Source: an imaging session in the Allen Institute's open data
# Cells that work between the pictures: a slow visual trace in the cortex of a mouse that stopped licking

When a picture flashes again and again in front of a mouse, one expects its visual cortex to answer each flash and rest in between. In this patch of primary visual cortex the grey intervals were nearly as busy as the flashes. About one in ten of the imaged excitatory cells was active mainly while the screen was blank, and mainly when a particular picture had just been on it. These cells grew more active as their picture repeated, were cut back by every flash, and carried on briefly after the picture had been replaced.

That looks like a memory, and the task calls for one. Yet the mouse had all but stopped doing the task, and the trace was weaker when the eye had just moved. My best guess is that it is closer to an afterimage than to something held in mind. It is one of three ways in which this circuit registered the recent past, alongside an enlarged response to a change of picture and a ramp of activity that grew with the time since the last flash.

## The circuit and the experiment

The 208 cells lay 275 µm deep, probably in lower layer 2/3, within a field about 400 µm wide. Excitatory cells at this depth combine input from layer 4 with input from their neighbours and from other cortical areas, and send the result on to higher visual areas. Among the inhibitory cells that control them, VIP cells inhibit somatostatin cells and can thereby release the excitatory cells. No inhibitory cells were recorded here.

The cells made the calcium indicator GCaMP6f and were imaged about 11 times a second. Below, "activity" means firing inferred from rises in calcium, which favours bursts over single spikes. Ranges in brackets are 95% confidence intervals, and grey or gold bands mark flashes.

The mouse, an adult female, was head-fixed on a running disc. For an hour, one of eight natural pictures appeared for 250 ms, followed by 500 ms of grey. Each picture repeated, typically 12 times, before another replaced it. A lick just after such a change earned water. Another 188 flashes were simply left out.

She knew these pictures from 56 earlier sessions. On this day she licked for only 8 of 346 changes that could have earned water, although she ran for three quarters of the hour. The session therefore shows a highly trained cortex that was mostly aroused and almost never rewarded. All the measurements come from this one mouse and one imaging plane.

## 1. Two sets of cells take turns

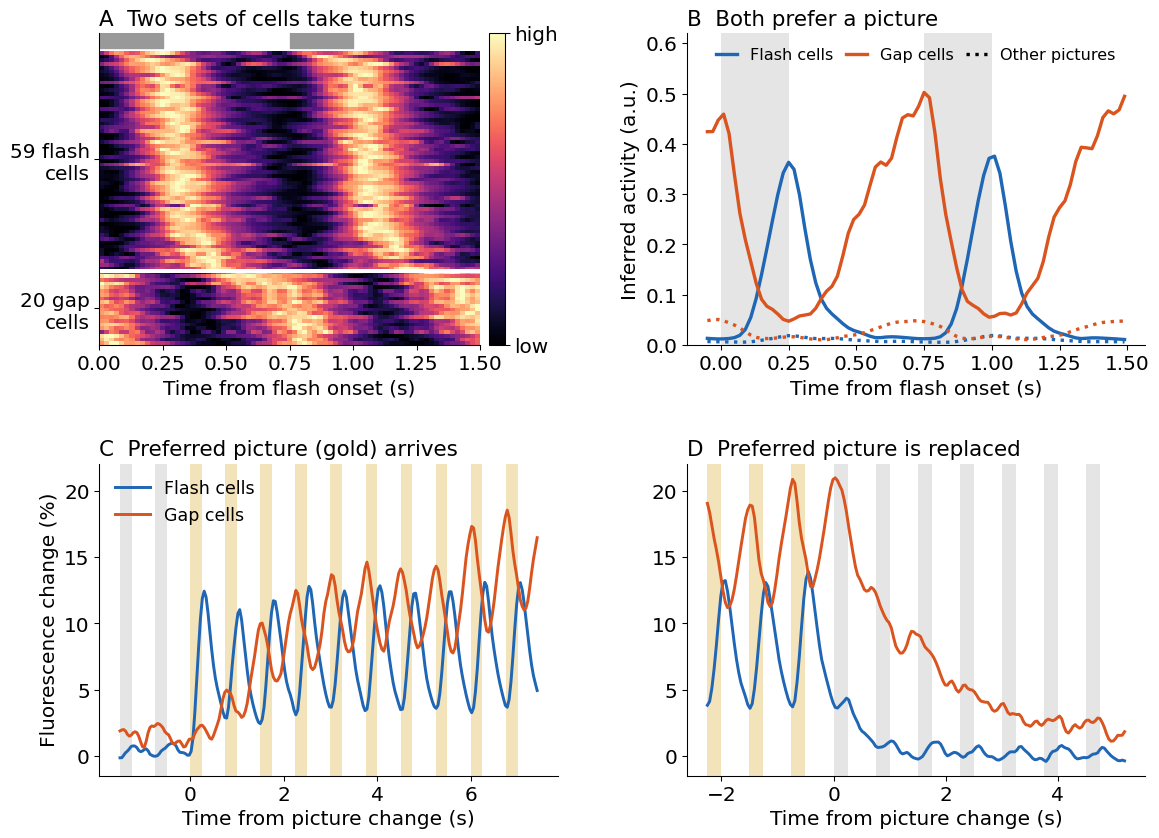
Ninety-three cells clearly preferred one picture to the rest, although the count depends on how strictly preference is judged. Of these, 59 brightened with the flash and 20 brightened during the grey interval (panel A, each cell scaled to its own range). I will call them flash cells and gap cells. The other 14 had no clear timing. With the pictures' labels shuffled, no more than two cells ever qualified.

Flash cells reached half their peak fluorescence a median of 180 ms after picture onset. Most fell between 110 and 260 ms, and they kept roughly the same order in separate halves of the trials (rank correlation 0.63). Gap cells were least active just when flash cells were most active. On average they then climbed through the grey and peaked as the next picture arrived (panel B). About a third peaked earlier, some 300 ms after picture offset.

Both sets were selective. On trials not used to identify them, flash cells were about 15 times as active with their preferred picture as with the others, and gap cells about 8 times. Between them, the gap cells covered seven of the eight pictures. They were scattered among the flash cells, and although they made up a tenth of the population they supplied a third of its activity during the grey. Two strong cells gave about 40% of that share. During repeats, the whole population was 91% as active in the grey as it was around the flash.

The timing belongs to the cells themselves. All 20 showed it in their raw fluorescence, while the surrounding mesh of axons and dendrites, the neuropil, followed the flash at 18 of the 20 sites. All 20 also kept their timing and preference after allowing for running, pupil size, gaze and brain movement.

Earlier work on this task noted that some excitatory cells respond after picture offset, but described ramping before a flash as typical of VIP cells and rare in excitatory ones (Garrett and colleagues, eLife, 2020). Here too it was a minority behaviour. The ramp may reflect a picture-specific drive that emerges as the inhibition recruited by the flash wears off.

## 2. Repetition weakens flash cells and strengthens gap cells

Flash cells did their adapting in one step. Their activity on the second flash of a preferred picture was 44% of that on the first, and 59% on the seventh to tenth. The mouse often slowed at a change and then sped up again, and this apparent recovery largely vanished at matched speeds. The rise in fluorescence with each flash fell less, to 67% and 76%, and leftover calcium kept the peaks nearly level (panel C above). Seventeen of the 59 declined reliably, while four grew stronger.

Gap cells went the other way. They were only weakly active after the first flash of their picture. By the seventh to tenth they were 3.5 times as active, with most of the growth in the first three repeats. Fifteen of the 20 increased.

Part of this growth also came from running. At matched speeds the increase was 2.4-fold (1.6 to 3.7), and without the two strongest cells it was 2.0-fold. Lingering calcium also exaggerates it. The fresh rise in fluorescence within each gap grew only 1.6-fold at matched speeds, which was borderline. Roughly a doubling is the fair summary.

Gap cells were also slow to let go. After their picture was replaced, they were about five times as active as usual in the first gap and three to four times in the second. By the third gap, about two seconds after the change, little excess remained. Their fluorescence mostly just decayed, with small bumps in the gaps (panel D), so slowly clearing calcium may account for part of this tail. It appeared only in cells that were already active: a gap cell that had been silent just before the change showed no trace of the old picture afterwards.

Other work shows that layer 2/3 contains both depressing and sensitizing excitatory cells, with the balance set by different kinds of inhibition (Heintz and colleagues, Nature Communications, 2022). This session suggests that the two tendencies can occupy different parts of the stimulus cycle. The flash response emphasizes what has just changed, and the gap response emphasizes what has been there for a while.

## 3. The slow trace is stronger when the eye is steady

Where the mouse was looking mattered to both sets. Horizontal eye position predicted the response to the preferred picture in 45 of 59 flash cells and 12 of 20 gap cells. In those cells it typically explained about an eighth of the variation from flash to flash. That is expected when an eye movement slides a different part of the picture over a cell's receptive field.

Gap cells also depended on how long the eye had stayed put. Well into a run of their picture, they were 2.8 times as active (1.7 to 4.7) after three seconds of steady gaze as just after a gaze shift, at matched eye position and running speed. Flash cells were indifferent, with a ratio of 0.94. Gaze shifts tended to follow slowdowns, however, and allowing also for recent running, pupil size and the number of repeats left gap cells a ratio of 1.9 (1.4 to 2.7). The strongest cells carried most of this effect, and 13 of the 20 went in this direction.

Gap activity may therefore build when the same picture falls repeatedly on the same part of the retina. This is how a negative afterimage behaves. Adaptation to the light and dark parts of a picture makes a uniform screen act like a faint reversed copy, which could drive a different set of cortical cells from the picture itself. The real picture would cancel that copy each time it returned.

This mechanism is a guess. The adaptation could lie in the retina, thalamus or cortex, and the absence of any trace in previously silent cells would also fit bursts that sustain themselves locally. Showing a picture and then its photographic negative would help to decide.

## 4. A missing flash reveals cells that flashes hold down

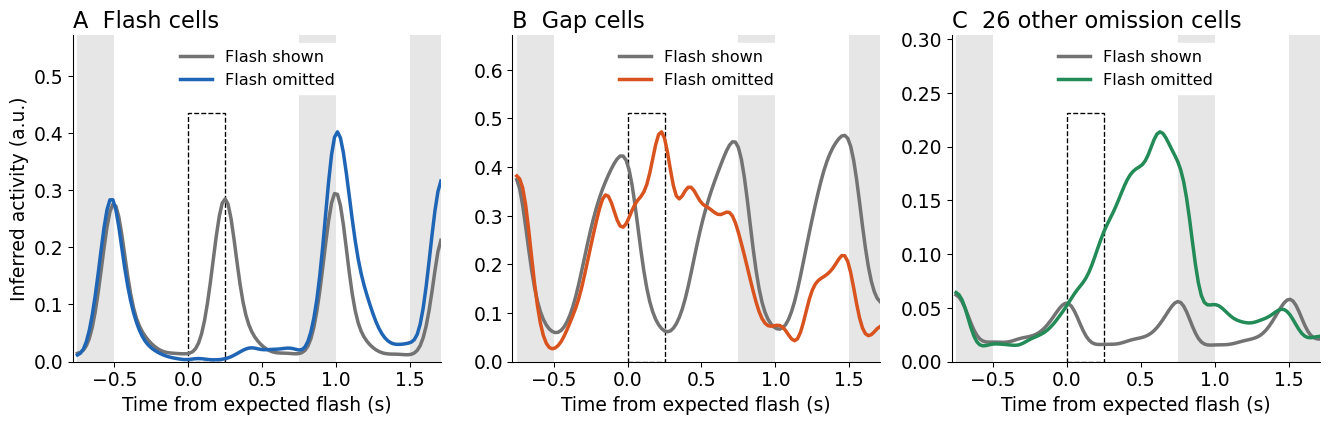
When a flash was left out (dashed box), flash cells did not fill it in. Their activity was 5% of the normal response, and their response to the next real flash was about 40% larger than usual, as expected from a longer recovery.

Gap cells carried on through the 1.25 seconds of grey, but were only half as active as usual in the following gap. Comparison with omissions shows that a flash normally cuts their activity by about 80%. The cut was similar during runs of preferred and other pictures, which would fit inhibition pooled from many differently tuned neighbours. Part of it may be specific, though. After their preferred picture, a different picture cut their activity by only about 60%, against 80% for a repeat.

In all, 32 cells (15%) were reliably more active when a flash was omitted than when it was shown. Six were gap cells. The other 26, most with no clear picture preference, ramped up more than tenfold from their low point and peaked some 0.6 seconds after the missed flash was due. The next picture shut them down. Across all 208 cells, activity during an omission was 1.75 times that during an ordinary repeat. The mouse slowed slightly at omissions, but all 32 cells kept their response at matched speeds.

These cells need not be signalling surprise. Their ramp began before the flash was due, and it began in ordinary gaps too (panel C). An omission let it continue. One result goes against pure release from suppression, however. During omissions they were about twice as active as when the mouse ran at a similar speed in front of a long-lasting grey screen, although there were only 30 seconds of such running to compare. A rebound or an expectation could supply the extra.

With familiar pictures, VIP cells are known to be suppressed by each flash and to ramp through omissions (Garrett and colleagues, 2020). The excitatory cells here trace much the same curve. They may be released by VIP cells, or share an input with them.

## 5. The cortex marked changes whether or not the mouse reacted

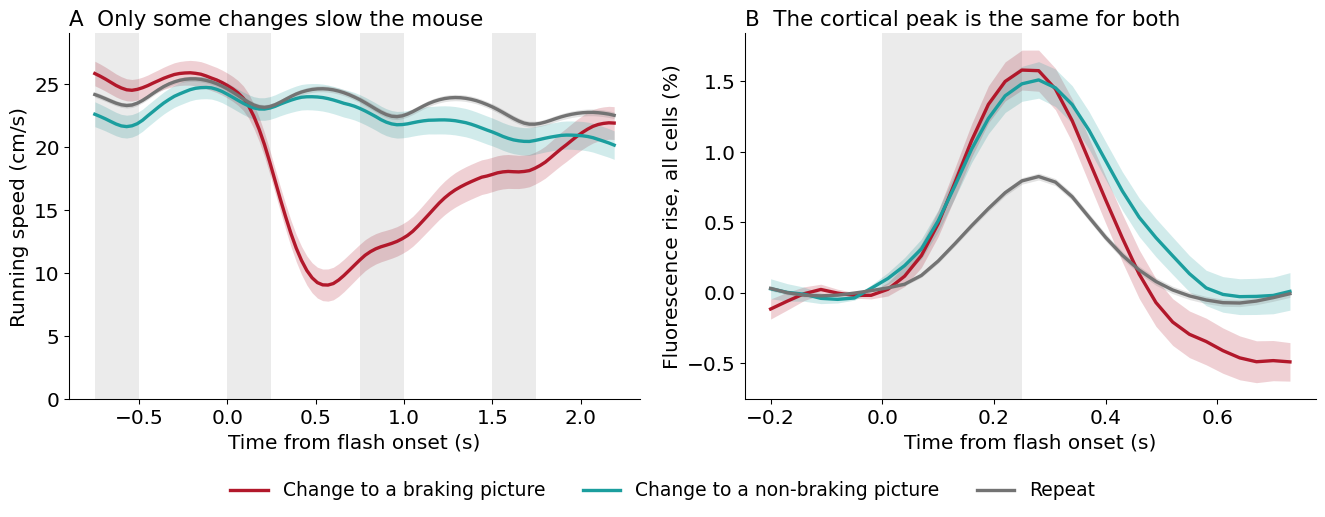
A change of picture doubled the population response. About seven cells had a detectable burst on a change, against three on a repeat, and 40 cells were individually enhanced. This happened with almost no licking or reward, so it requires neither.

The mouse had not stopped noticing. On 234 changes when she was running and did not lick, she at least halved her speed 38% of the time, compared with 10% on repeats. The braking began about 200 ms after the new picture appeared. Mice in this task typically stop running in order to lick, so this may be the first half of a learned response whose second half had dropped out.

Braking depended heavily on which picture arrived. Three pictures triggered it on 56 of 79 changes (71%). Three others did so on 11 of 96 (11%), no more than a repeat. The pattern across pictures held between the two halves of the session (correlation 0.86), and six of her eight rewarded licks followed one of the three braking pictures. The departing picture mattered too. She braked on 33 of 35 changes from a non-braking to a braking picture, 11 of 25 between braking pictures, and 2 of 44 from a braking to a non-braking picture.

The size of the cortical change response did not explain this. Mean fluorescence rose by 1.6% for braking pictures and 1.5% for non-braking pictures, against 0.8% for repeats. The two change responses parted only after the mouse had slowed. From trial to trial, the size of the response was unrelated to braking (correlation 0.05).

Mice working at this task also detect some changes better in one direction than the other. A model in which short-term synaptic depression supplies the memory partly reproduces that asymmetry (Hu and colleagues, PLoS Computational Biology, 2021), and the one-step adaptation of flash cells fits this account. But a threshold on the summed output of this patch would not reproduce what the mouse did. Downstream circuits may weight some cells more than others, or she may have relied on a part of the picture that this patch does not see.

## 6. Drowsiness removed most of the picture signal

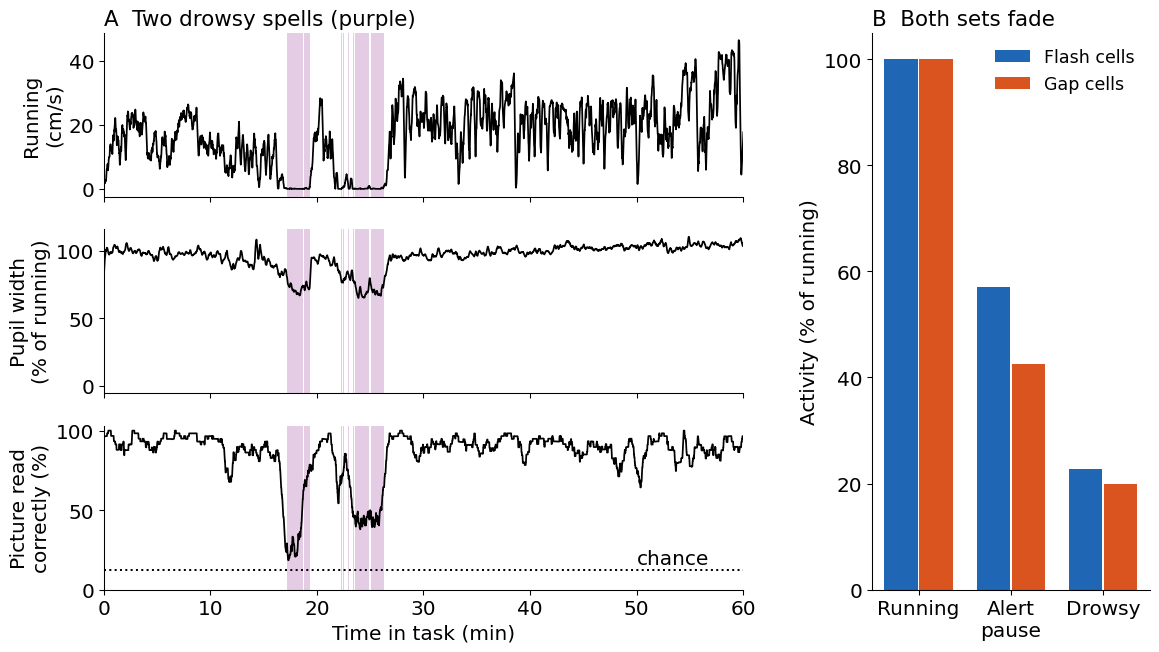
Twice, for about five minutes in total, the mouse stood still, her pupil narrowed to 70% of its running width and her eye opening shrank by a fifth. I call this drowsiness, although sleep was not measured.

Flash cells fell to 23% of their running activity and gap cells to 20%. The omission ramp shrank at least as much. Stopping alone did less: in the few brief pauses with the pupil still wide, flash cells kept roughly 60% and gap cells roughly 40%. In drowsiness the neuropil response also peaked later, at about 350 ms instead of 270 ms.

Information went with the activity. The picture on a single flash could be identified from the cells' fluorescence 93% of the time during running, 78% during alert pauses and 44% during drowsiness, where chance is 12.5%. The neuropil alone did as well, so these figures describe the whole patch of tissue. It had not merely switched to another code. A readout fitted to drowsy trials alone reached 38%, against 82% for a similar number of running trials.

The loss reversed when she ran again, so bleaching or slow drift cannot explain it, and most of it remained at matched eye positions. The 30 or so drowsy changes evoked about 1.7 times the activity of a repeat (0.9 to 2.7), too uncertain to show whether the comparison with the previous picture survived.

Running and arousal are known to raise visual responses in these cells, probably through neuromodulators and altered inhibition. The four- to fivefold range here may overstate that effect, since a smaller pupil and lowered lid admit less light and calcium imaging magnifies changes in bursting.

## 7. Cells were weakly coupled, apart from small scattered groups

During running, two cells' fluctuations around their usual responses were barely related, with a mean correlation of 0.013, although imaging noise dilutes such values. Flash cells that preferred the same picture were a little more alike (about 0.03) than those that preferred different pictures (0.01).

A few groups stood out. In the clearest, six cells up to 335 µm apart rose and fell together while one picture was being shown, with a mean correlation of 0.54. Much of it came from five of that picture's 42 runs. Their correlation dropped to 0.1 or less during other pictures and 0.02 on a long grey screen. The distances rule out light spilling between most pairs.

All six favoured the same narrow band of eye positions, where they were about four times as active. They may all respond to one feature of that picture when the eye brings it into place. Measured gaze removed little of their correlation, which stayed at 0.49, so finer eye movements, shared input or connections among the cells may supply the rest. Two groups of four behaved similarly during another picture, each at its own eye position. I picked these groups for their strong correlation, so they say little about how often this occurs.

## What this suggests about the circuit

In this aroused mouse, which had seen the same pictures for weeks, activity alternated between two populations. Each flash drove a few selective cells, most strongly when the picture had just changed, and held down another set. In the grey, some of those cells reflected which picture had just been shown, perhaps as an afterimage, and others ramped until the next one arrived. All of this ran with almost no reward, and most of it faded with drowsiness. Whether the rest of the brain uses the activity between pictures when the mouse is working for water is something this session cannot show.

